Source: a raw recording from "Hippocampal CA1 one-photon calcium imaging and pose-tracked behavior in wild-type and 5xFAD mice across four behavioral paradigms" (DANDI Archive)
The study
The authors image dorsal CA1 through a GRIN lens with a head-mounted miniscope in freely moving mice, in open fields and a contextual fear task. In some tasks wild-type and 5xFAD (amyloid model of Alzheimer's disease) mice receive saline or MK-801, an NMDA-receptor blocker.

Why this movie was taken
It is one of 201 sessions collected to ask how CA1 cells represent place, movement, objects and context across days, genotypes and treatments; it was not chosen for its content. Male 5xFAD mouse F05, 12 months old, is on day 2 of 3 in a round 98 cm open field, about 17 min after MK-801 (0.3 mg/kg i.p.). GCaMP6s brightens as calcium rises in active neurons. Left: fluorescence, fixed contrast. Right: local dF/F above each pixel's 30th percentile, diffuse background removed, black 0 to white +37.3%; field-wide changes show only on the left. The 59.4 s clip has 178 frames, each averaging 10 (about 0.33 s); pixels are 2.53 µm. The video was motion-corrected by the authors; compression leaves blocky texture. The mouse is in the centre zone at 0-3.0 s, the middle zone to 5.6 s, then by the wall. Speed is highest at 2-4 s (mean 20 cm/s); rearing is scored at 7.3-8.9, 9.7-12.2, 14.0-15.0, 16.1-19.1, 28.1-28.9 and 43.1-43.8 s.

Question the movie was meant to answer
Which CA1 cells change in calcium, when and where, and does this relate to the animal's movement, rearing or location?

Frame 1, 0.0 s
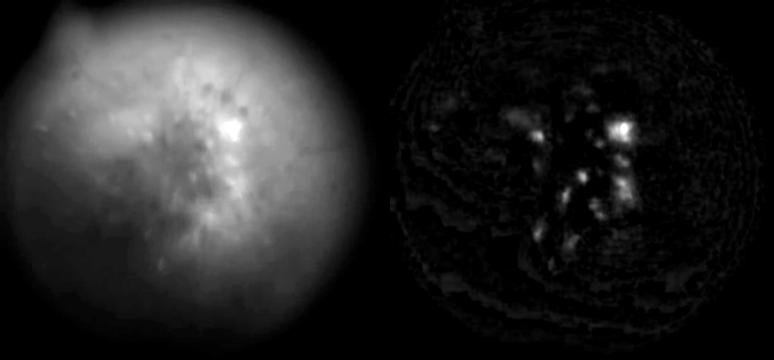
The cells here are neurons of dorsal CA1, mostly pyramidal cells packed in a thin layer under the GRIN lens. CA3 and entorhinal inputs excite them, and local interneurons restrict which of them fire. When a cell fires, calcium enters through voltage-gated channels and GCaMP6s brightens, then fades over a second or more, so each signal reports recent spiking. In healthy mice many pyramidal cells fire as place cells, and NMDA receptors support the plasticity that stabilises those fields. This mouse is 12 months old, an age when 5xFAD brains are known to carry heavy amyloid and synapse loss, and MK-801 is blocking its NMDA receptors. The recording asks whether cell activity still follows location, running or rearing.

With the mouse in the centre zone, a sparse subset is already active: roughly a dozen compact spots stand above their own baselines, while most of the field is quiet. The strongest is a patch with one intense core, probably a vigorously firing cell with overlapping neighbours, and it is bright in raw fluorescence too. Below it a looser group is moderately active, and scattered single cells glow opposite. These cells probably fired before the clip began; one frame cannot link them to place or movement.

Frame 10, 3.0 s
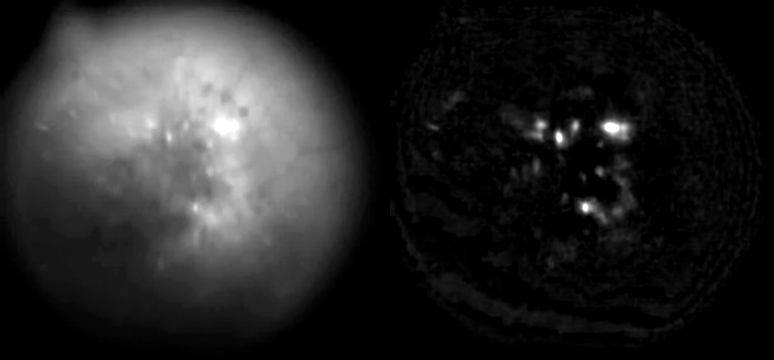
CA1 is passing activity from one small set of cells to another as the mouse speeds up and leaves the centre zone. The cells lit at the start mostly fade over 2-3 s without re-brightening, as expected when spiking stops and calcium is cleared from GCaMP6s. Between 2.0 and 2.7 s a new set switches on: one intense cell below the dark central area and two cells above it, one still climbing at 3.0 s, with another brightening beside the upper pair. They brighten in raw fluorescence too, and more than the tissue around them, so these are local calcium rises. Tissue-wide fluorescence also climbs about 7% from 1.7 to 3.0 s, which could be summed neuropil activity, blood volume or focus.

The strongest patch now resolves into at least two neighbours: a second cell lights beside the first by 0.7 s and then outlasts it.

The new cells' onset coincides with the fastest running, but position is changing too, so one pass cannot separate speed from place coding. Such firing under MK-801 is plausible because AMPA receptors can still drive spikes; in other mice the drug weakened CA1 calcium signals and disturbed place maps without silencing the cells (PMC11592077).

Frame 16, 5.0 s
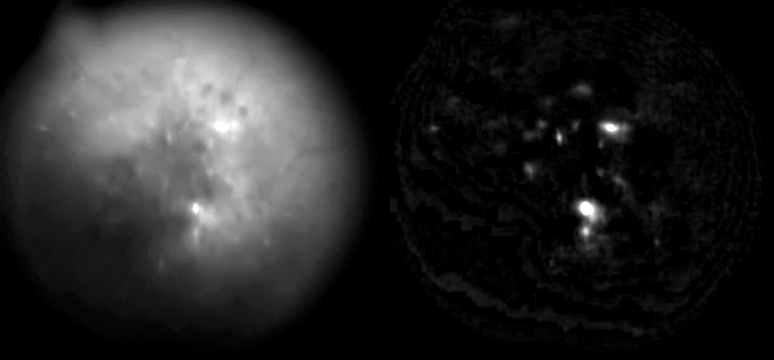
One cell is firing a second, stronger bout while most of the others fall silent. The intense cell below the dark central area dims slightly up to 4.0 s, then jumps within one frame and stays bright to 5.0 s, in raw fluorescence too. GCaMP6s sums calcium from closely spaced spikes, so this probably reports a burst or several bursts. Its broader glow could be scattered light from this brighter cell or an overlapping neighbour. A separate cell just below it starts at about 4.4 s and is still climbing.

The cells recruited during the run fade gradually, as does the weak arc beside the lower cell, consistent with calcium clearance after spiking slows. The strong upper patch shrinks slowly toward its core. Tissue-wide fluorescence follows the run more closely: it peaks at 4.0 s, about 11% above its level before the run, and has lost more than half of that gain by 5.0 s. Summed neuropil activity could do this, but so could blood volume or focus.

The new burst begins as the period of fastest running ends, with the mouse in the middle zone, so peak speed alone explains it poorly. A place-related response is possible, but needs repeat visits to test.

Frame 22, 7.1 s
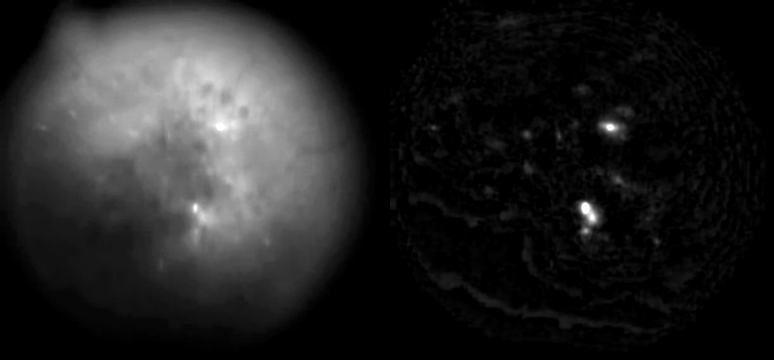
A neighbour joins the most active cell shortly after the mouse reaches the wall. The intense cell below the dark central area shrinks slowly from 5.0 to 6.4 s, as expected if its burst has ended and calcium is clearing. A second core then lights on its flank at 6.7 s and is distinct by 7.1 s, in raw fluorescence too. The earlier glow lay on this same side, so an overlapping neighbour now explains at least part of it better than scatter alone. The small cell just below peaks by about 5.4 s and fades.

Elsewhere, one cell in the upper group flares at 5.4 s and decays within about 1.5 s, probably after a brief burst, while the strong upper patch persists with only slow decline.

The neighbour starts about 0.6 s before the first scored rear, so it could reflect wall location, slowing or preparation to rear. Later rears at the wall can test this.

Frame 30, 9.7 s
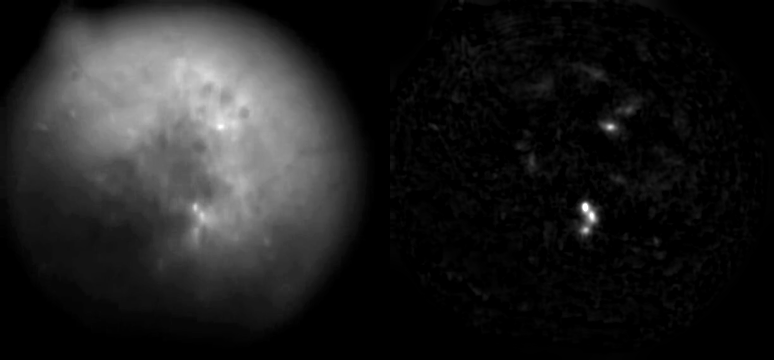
Two of the three clustered cells below the dark central area fire again during the first scored rear. The flank neighbour dims until about 8.1 s, then recovers by 8.7 s. The small cell beneath it re-brightens from about 8.4 s. Because calcium clearance alone can only dim a cell, both probably received fresh spikes. The original intense cell instead shrinks slowly, so the three are not simply sharing one cell's scattered light. Shared excitatory input could explain the close timing of the two rises, but coincidence is also possible.

The strong upper cell continues its slow decline, consistent with little or no new firing. Broad, faint patches appear above and beside it around 8.1-8.7 s and change shape by 9.7 s. They could be neuropil or out-of-focus cells, but tissue shift during rearing could also produce them.

Both re-firings begin after the rear starts at 7.3 s and outlast its end at 8.9 s, so they do not mark rear onset. Wall location remains an alternative; the next rear, beginning now, offers another test.

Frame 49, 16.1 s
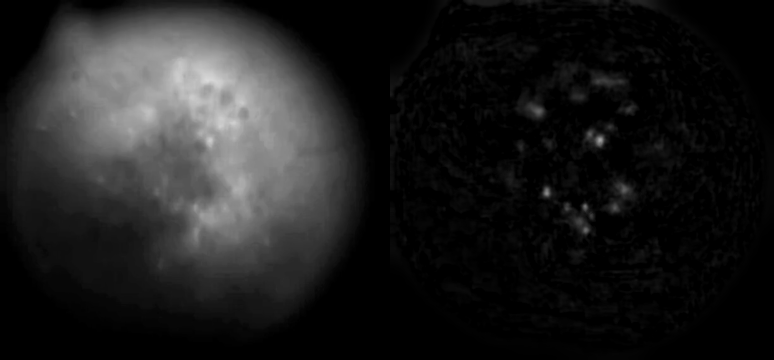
CA1 activity passes from the tight three-cell cluster to a looser, more scattered set while the mouse stays by the wall. The original intense cell and its flank neighbour fade steadily to faint remnants by 16.1 s, consistent with calcium clearance after spiking slows. The small cell beneath them brightens again by 11.8 s, stays bright at 12.8 s, then declines, so it probably received fresh spikes.

New cells join in turn: one beside the dark area flares by 11.8 s and is fading by 12.8 s, and another below the former strong upper cell appears by 14.1 s and peaks near 15.1 s. Broader glows at 12.8 and 14.1 s also brighten raw fluorescence and fade over seconds, suggesting deeper, out-of-focus cells or neuropil more than brief tissue shift.

The flank neighbour does not re-fire in the second or third rear, which weakens a rearing explanation for it. The lower cell rises in the first two rears but not clearly the third. Different cells accompany each rear, so changing position along the wall remains plausible.

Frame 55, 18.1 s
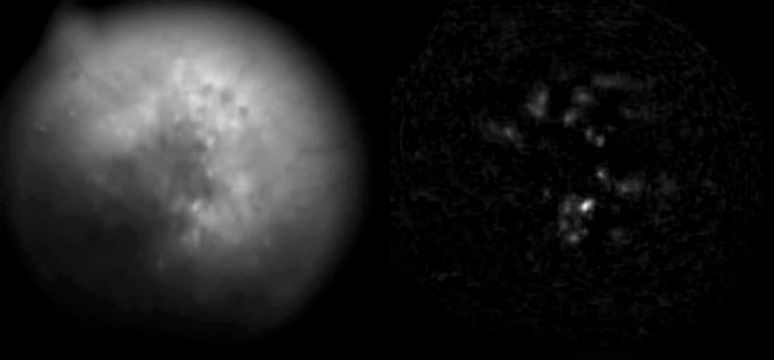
CA1 goes from quieting to recruiting new cells in the middle of the longest rear so far. For the first 1.4 s, the scattered cells mostly dim together, consistent with calcium clearance and little new spiking. The pair in the former strong upper patch and the isolated cell beside the dark area both fade. A compact cell at the top edge of the group below the dark area then lights within one frame at 17.8 s and is stronger at 18.1 s, in raw fluorescence too, so it is probably bursting. Its new light is tilted and centred about 8 µm from the remnant of the cell that fired at 4.4 s, so it is probably an overlapping neighbour, not the same cell. A smaller cell above it climbs from 17.5 s.

Several softer upper patches brighten from 17.5 to 18.1 s, the later ones almost together, while tissue-wide fluorescence rises about 9% from 17.1 s. Shared input to deeper cells or neuropil could do this, but blood volume or a focus change remains possible.

Because this rear began at 16.1 s, the compact cell's onset about 1.7 s later does not mark rear initiation. Head posture, wall position or internally generated activity remain possible.

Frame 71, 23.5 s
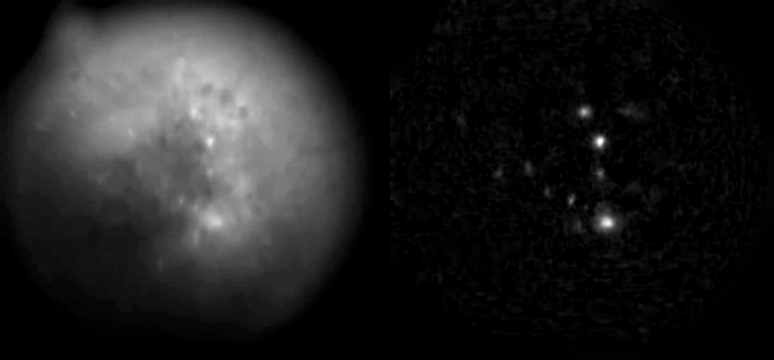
CA1 shifts from fading, diffuse signals to strong firing in a few separate cells, with no rear scored after 19.1 s. The cell that burst at 18.1 s dims by 19.1 s, while a neighbour that lit at 18.5 s fades more slowly and is still faintly visible at 23.5 s. Most soft upper patches are gone by 19.8 s, but one to their side brightens by 19.1 s and lingers for seconds, favouring deeper cells or neuropil over brief tissue shift there.

Three cells then peak in turn: an upper cell near 21.5 s, the cell beneath it near 22.5 s, and a cell beside the group below the dark area by 23.5 s. All brighten in raw fluorescence, so they probably burst. The middle one lies where a cell fired at 14-15 s, so it is probably the same cell recruited again. The last cell's wide halo suggests scattered light or overlapping cells.

Steps of about a second are far slower than ripple replay, which in other work lasts around 100 ms. The mouse averages only 1-3 cm/s here, so crossing one place field after another is an unlikely source of this order. Internally generated activity, head movement or unrelated bursts fit better; rearing is not needed for strong firing.

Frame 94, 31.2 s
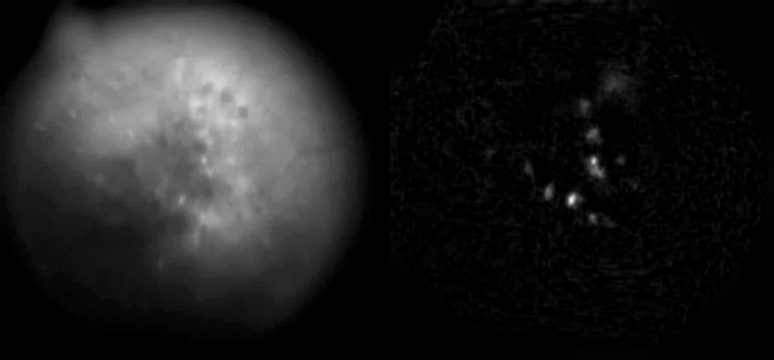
CA1 keeps handing activity on, with each small group holding the lead for only about 1-2 s. The three cells that peaked in turn fade over several seconds, consistent with calcium clearance after their bursts. A patch on the opposite side of the dark area then flares by 26.2 s, a soft one beside the dark area by 27.5 s, and the group below by 28.5 s. Overlapping neighbours in the central column brighten by 29.9 s, and a compact cell at the top edge of the lower group dominates at 31.2 s, in raw fluorescence too.

This last cell jumps within one frame at 30.9 s and probably burst. It matches the neighbour that lit at 18.5 s, not the cell that fired at 18.1 s. A cell near it, weakly lit at 24.8 s, also re-brightens at 29.9 s, and the brightest of the lower group at 28.5 s lies where the early cluster's flank neighbour fired, so some cells are recruited repeatedly.

Only the lower group brightens around the 28.1-28.9 s rear. The stronger central and compact signals appear after it, again suggesting that rearing is not the main driver. A revisited wall location or internally generated sequences could explain them.

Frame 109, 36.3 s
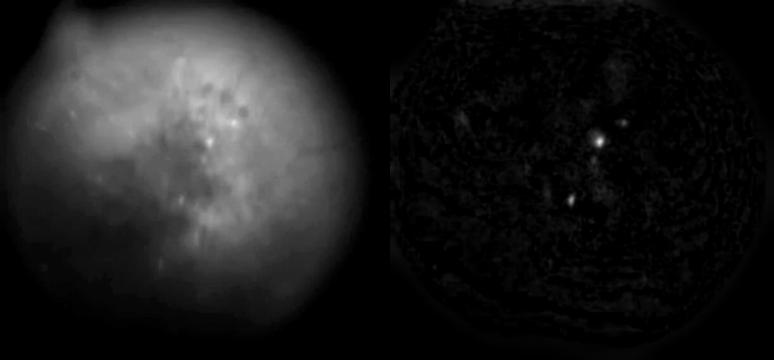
CA1 quiets for almost two seconds, then recruits two cells nearly together with no rear scored. From 31.2 to 32.9 s the rest of the lower group and the central column dim without re-brightening, consistent with little new spiking; only the compact cell that led at 31.2 s still climbs a little, to a peak near 31.9 s. Between 32.9 and 33.6 s an intense cell switches on in the central column, with a smaller cell beside it, and both also brighten in raw fluorescence. The stronger cell is brightest near 34 s and then declines, so it probably fired a burst or several close together. It matches the cell that led near 22.5 s and fired at 14-15 s, so this is its third bout, at intervals of about 8 and 11 s.

The pair's close onsets could reflect shared excitatory input, overlapping place fields or coincidence. The compact cell fades slowly, with a time constant near 9 s against about 4 s for the intense cell. Occasional extra spikes or slower calcium clearance could explain this, and neither can be assigned to amyloid or MK-801 here.

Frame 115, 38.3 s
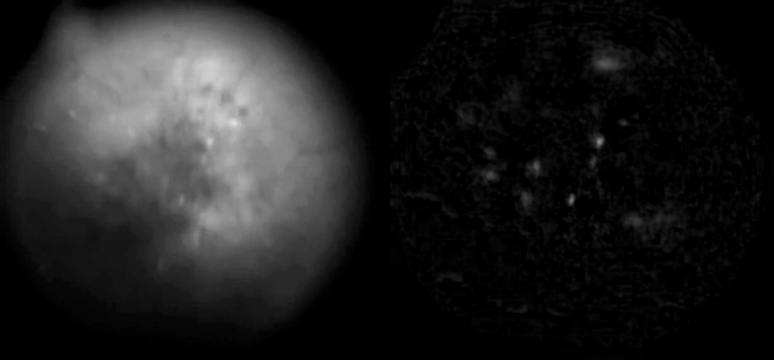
CA1 moves from a quiet phase into spread-out recruitment, with several separate groups rising within about 0.7 s and no rear scored. Until 37.3 s almost nothing new starts: the intense central-column cell and its small neighbour fade, consistent with calcium clearance, while the compact lower cell stays visible, dimming only slowly. Tissue-wide fluorescence, however, is already climbing and gains about 10% from 36.3 to 38.3 s.

Small cells on the opposite side of the dark area then emerge faintly at 37.6 s, and by 38.3 s at least four spots there are active. A broad upper patch brightens sharply in the last frame, in raw fluorescence too, along with a weaker diffuse area beside the lower group. Their soft outlines suggest deeper cells or neuropil.

Near-simultaneous onset across distant sites, on top of the tissue-wide rise, probably reflects shared excitatory input or a common change in behavioural state. The dark spots and vessels stay in place, which argues against sideways tissue movement, though blood volume or a small focus shift could contribute to the diffuse signals.

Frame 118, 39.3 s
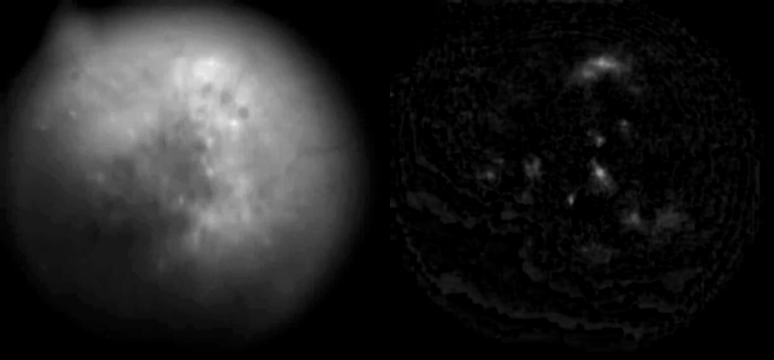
CA1 moves from brief, scattered recruitment to stronger activity at two sites, while tissue-wide fluorescence also rises. In the central column, a cell below the one that led at 34.6 s goes from a faint smear at 38.6 s to a bright core by 38.9 s, in raw fluorescence too, so it probably fired a burst. Its fan-shaped flank was already rising before the core stood out, which suggests an overlapping cell or local neuropil as well as scattered light. The upper patch strengthens and spreads sideways over the full second, probably as adjoining deeper cells or neuropil join in.

The cells across the dark area fade unevenly, and one softly recovers by 39.3 s, so their shared onset did not become sustained joint firing. The site beside the lower group peaks by about 38.9 s, then dims.

The broad raw rise could reflect summed neuropil activity driven by common input, though a blood-volume or focus change remains possible. No rear is scored, so rearing is not required.

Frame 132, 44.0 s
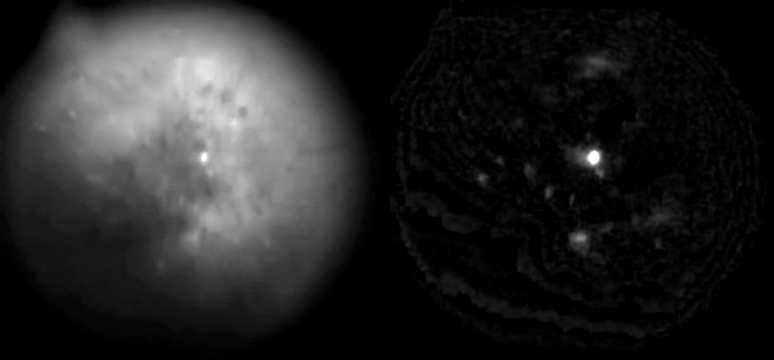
One central-column cell fires progressively harder while activity recruited earlier dies down. Only a faint tip shows just above the cell that burst at 38.9 s until 42.0 s; an intense cell then lights there at 42.3 s and is a sharp bright point in raw fluorescence by 44.0 s. Its rise comes in steps, one at 42.3-42.6 s and another at 43.3-43.6 s, so it probably fired at least two bursts that added calcium faster than it was cleared. It lies about 40 µm from the cell that led at 34.6 s, so it is a different cell, and about 13 µm from the core seen at 29.9 s, so probably an overlapping neighbour of that one. The lower neighbour fades meanwhile, so the two are not simply firing together.

Across the dark area, a compact cell that had re-brightened at 29.9 s lights again by 40.0 s, stays active to about 41.6 s, then fades. The upper patch declines slowly.

The leading cell's first step precedes the 43.1-43.8 s rear, so rear onset did not start it, but the second step falls within the rear, so rearing or preparation for it could contribute. A lower-group cell is clear only by 44.0 s, around the rear's end.

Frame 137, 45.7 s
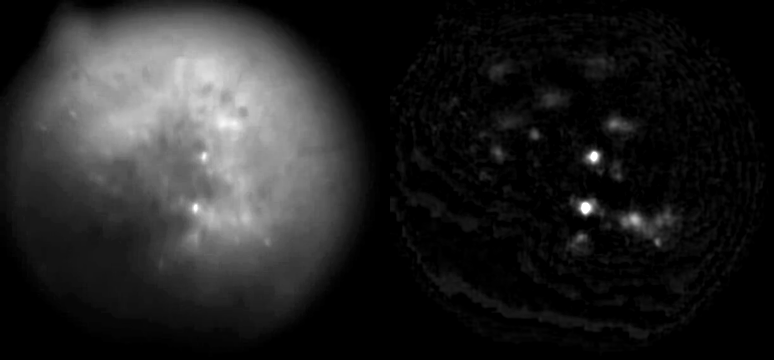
CA1 recruits a second strongly firing cell just after the rear, then activity spreads to several sites. A compact cell at the top edge of the lower group, silent at 44.0 s, lights by 44.3 s and nears full strength by 44.7 s, in raw fluorescence too. Its rise is much faster than the central-column cell's earlier climb, so it probably fired a tight burst; staying bright to 45.7 s could reflect further spikes or slow calcium clearance. The central-column cell meanwhile shrinks slowly, as does the lower-group cell lit at 44.0 s, so their spiking has probably slowed.

A soft cluster beside the lower group builds from 45.0 s, small cells across the dark area join, and an upper cell flares at 45.7 s. Tissue-wide fluorescence peaks near 45.0 s. Shared excitatory input or a state change after rearing could explain this staggered recruitment.

The bursting cell matches, to within about a micrometre, the intense cell of the early cluster that fired at 2.4 and 4.4 s, and not the leaders at 18.1 or 31.2 s. Its earlier bouts came in the centre and middle zones around fast running, and this one comes by the wall at low speed just after a rear. One small place field or a fixed link to running or rearing therefore explains it poorly.

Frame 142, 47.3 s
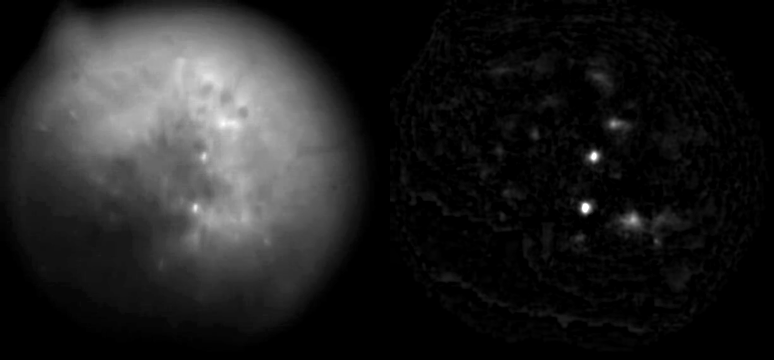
CA1 stops recruiting and quiets at nearly all sites together, with no rear scored. The soft cluster beside the lower group and the upper cell that flared at 45.7 s are both strongest around 46.0 s and then dim steadily. The small cells across the dark area and the lower-group cell lit at 44.0 s sink to faint traces by 47.3 s. No compact cell clearly switches on, so the staggered recruitment after the rear was short-lived, and most of this is probably calcium clearance after spiking slowed.

The two compact cells, in the central column and at the top of the lower group, outlast the rest. Their halos shrink, but their cores stay at the display limit, which could hide part of their decline. They probably held more calcium after stronger bursts, though occasional extra spikes could also sustain them.

The cluster's core outlasts its diffuse flank, suggesting one active cell among weaker neighbours or neuropil. A shared drop in excitatory drive or growing local inhibition could explain the quieting.

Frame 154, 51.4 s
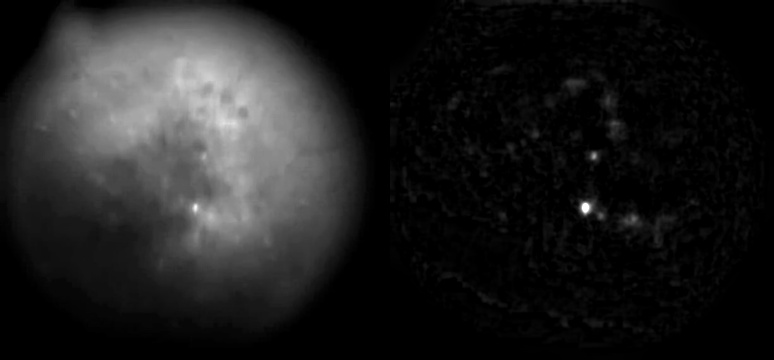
One CA1 cell fires a second bout while its former partner winds down, so the two compact cells that outlasted the last quiet phase now part ways. The cell at the top of the lower group narrows until 48.7 s, then widens sharply by 49.4 s and is still strong at 50.0 s, in raw fluorescence too, before shrinking again. Clearance cannot produce that rise, so it probably fired a fresh burst. The central-column cell instead fades throughout, consistent with calcium clearance and little new spiking.

Around the same time, an upper patch below the former strong site broadens by 49.4 s, and small cells across the dark area light in turn from 48.0 to 49.4 s. Both fade by 51.4 s, while faint glows appear farther up, probably deeper cells or neuropil, and a faint spot emerges beside the bursting cell from 51.0 s. Shared excitatory input could link these events. No rear is scored and the mouse averages only about 1 cm/s, so neither rearing nor arrival at a new wall location explains the renewed burst well. Head movement, internally generated activity or high excitability in that cell remain possible; amyloid-related hyperactivity, known from other work, cannot be distinguished here.

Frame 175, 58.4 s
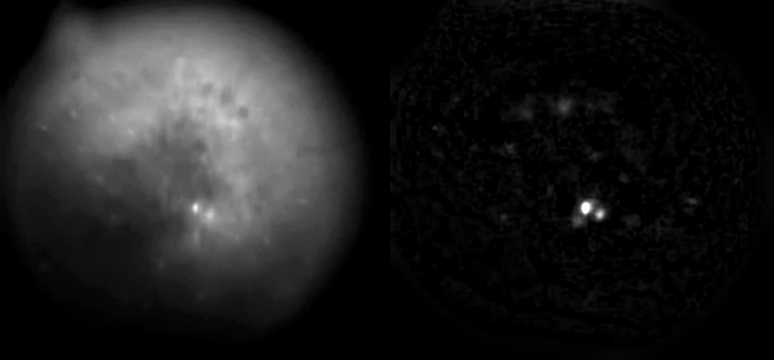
One CA1 cell fires a third bout since the last rear, and this time an immediate neighbour joins it. The compact cell at the top of the lower group starts to brighten by 53.4 s and is largest near 54.4 s. The neighbour, only a faint spot before, shows as a soft flank at 53.7 s and a separate bright core by 54.4 s, peaking near 55 s, in raw fluorescence too. Both probably received fresh spikes, then shrink through 58.1 s as calcium clears. At 58.4 s the compact cell jumps again, within one frame and in raw fluorescence, while the neighbour does not. It is therefore not just sharing its partner's scattered light or moving with the tissue; a fourth bout is starting in one cell only.

The central-column cell sinks to a trace, and small cells across the dark area light only briefly. By 58.4 s a soft patch appears beneath the pair, and upper patches strengthen, probably deeper cells or neuropil.

The bouts start at 44.3, 49.0, 53.4 and 58.4 s, about 5 s apart, with no rear scored since 43.8 s and speed at or below about 1 cm/s since 46 s. The mouse is barely moving, so repeated visits to one place are unlikely. Staying in a firing location, local input or raised excitability could explain them; this clip cannot separate amyloid or MK-801 effects.

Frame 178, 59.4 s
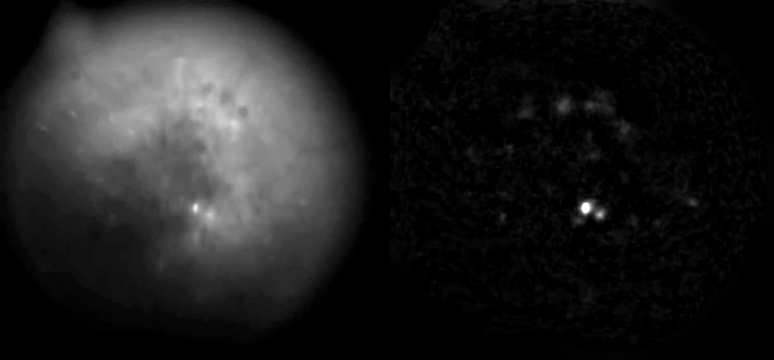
CA1 ends the clip with one cell completing a fourth bout while weak activity spreads through the upper field. The compact cell at the top of the lower group, which began to rise at 58.4 s, peaks near 58.8 s at about the strength of its earlier bouts and is declining again by 59.4 s. Its neighbour dims steadily throughout, so this burst was not shared by the pair as the last one was. The soft patch beneath them fades almost to background within a second, so it was probably a brief, weak response.

In the upper field, two soft patches brighten by 58.8 s and persist, one beside the patch already lit and one farther along the edge of the dark area, while the patch on the opposite side fades. Their staying in place favours deeper cells or neuropil with shared input, although a small focus shift remains possible.

No rear is scored and the mouse is almost still. Across the clip, strong bursts occur with and without rearing, so rearing alone does not explain them; testing place coding needs the mouse's path and repeat visits.

